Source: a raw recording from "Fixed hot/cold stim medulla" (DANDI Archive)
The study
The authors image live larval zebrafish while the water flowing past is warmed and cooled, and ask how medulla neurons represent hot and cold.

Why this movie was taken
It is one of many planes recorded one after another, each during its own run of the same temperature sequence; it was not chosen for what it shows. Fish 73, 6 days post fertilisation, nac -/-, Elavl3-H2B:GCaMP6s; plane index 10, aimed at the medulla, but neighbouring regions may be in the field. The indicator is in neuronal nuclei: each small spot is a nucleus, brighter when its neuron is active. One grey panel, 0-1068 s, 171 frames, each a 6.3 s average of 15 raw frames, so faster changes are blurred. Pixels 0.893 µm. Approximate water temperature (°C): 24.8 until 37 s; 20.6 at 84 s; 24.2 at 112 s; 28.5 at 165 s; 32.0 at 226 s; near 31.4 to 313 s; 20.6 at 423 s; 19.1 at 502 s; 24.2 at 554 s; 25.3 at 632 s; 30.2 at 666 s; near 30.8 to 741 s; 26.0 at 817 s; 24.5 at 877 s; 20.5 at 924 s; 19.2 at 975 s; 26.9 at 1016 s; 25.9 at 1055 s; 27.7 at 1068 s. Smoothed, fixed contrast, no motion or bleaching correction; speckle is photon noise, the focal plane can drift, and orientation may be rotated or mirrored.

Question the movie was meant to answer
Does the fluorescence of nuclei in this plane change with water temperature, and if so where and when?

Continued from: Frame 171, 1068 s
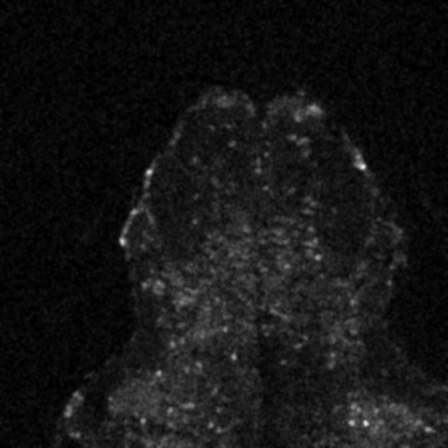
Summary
A zebrafish larva takes the temperature of the water, so its hindbrain must turn thermal input into swimming decisions. Here nuclear GCaMP6s gives a slow, indirect record of firing. In all three coolings, neurons in the broad tissue (probably rostral hindbrain) and in the oblique row beside it brightened while water was still well above its coldest. Brightness in the broad tissue peaked at two to nearly three times its warm level (75-82, 408 and 911-917 s), fell while the water was still cold, and was back to baseline soon after rewarming (by about 113, 528 and 993 s). An inner pair in the row stayed bright longer. A few nuclei on the side opposite the row fired during warming above about 27 °C (163-188, 214-232, 653-678 and, weakly, 1030 s). Midline nuclei flared repeatedly in brief bursts, and a probable struggle at 578 s recruited many regions. The brain also drifted through the plane with temperature, so the identity of single nuclei is often uncertain.

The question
Yes. About a third of detected nuclei brightened in every cooling, most clearly in the broad tissue on both sides and beside the narrowing; compare 289, 408 and 528 s. None did so by the same test at shifted times. Regional brightness rose at nearly the same times in three neighbouring planes of this fish and in two other larvae, so drift cannot be the main cause. The early peak and decline in sustained cold favour falling temperature or adaptation for most cells, and cold level for a few in the row. A small warm population exists: at least three nuclei rose in all three warmings, two of them transiently. Limits remain. The imaged depth follows temperature, skin spots change, and even dark neuropil is about a fifth to a third brighter in the cold, perhaps from scattered light or the indicator's own temperature dependence. The broad tissue gains far more than this and declines in steady cold.

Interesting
1. Two touching nuclei fired with each warming step and switched off while it stayed hot; their neighbour was slower and more sustained. A neighbouring plane held a nucleus at the same site with the same timing. Rate and level of heat may be signalled side by side. Confidence is moderate to high that the response is real. Stepped warm plateaus with motion-corrected volumes would separate the two.

2. The same midline nuclei flared at 396-408, 446, 484, 503, 515-521, 584 and 905-911 s, some in steady cold. This fits swim-related bursts, since medial hindbrain neurons are known to fire in time with swimming (PMC6134141). Confidence is moderate. Tail-nerve recordings in paralysed fish would show whether they accompany motor commands.

3. The oblique row did not act together: an inner pair outlasted its neighbours in the cold (433 and 967 s). Transient and sustained cold signals could sit side by side. Confidence is low to moderate, because drift exchanges nearby nuclei. Volumetric imaging with a calcium-insensitive nuclear marker would test this.

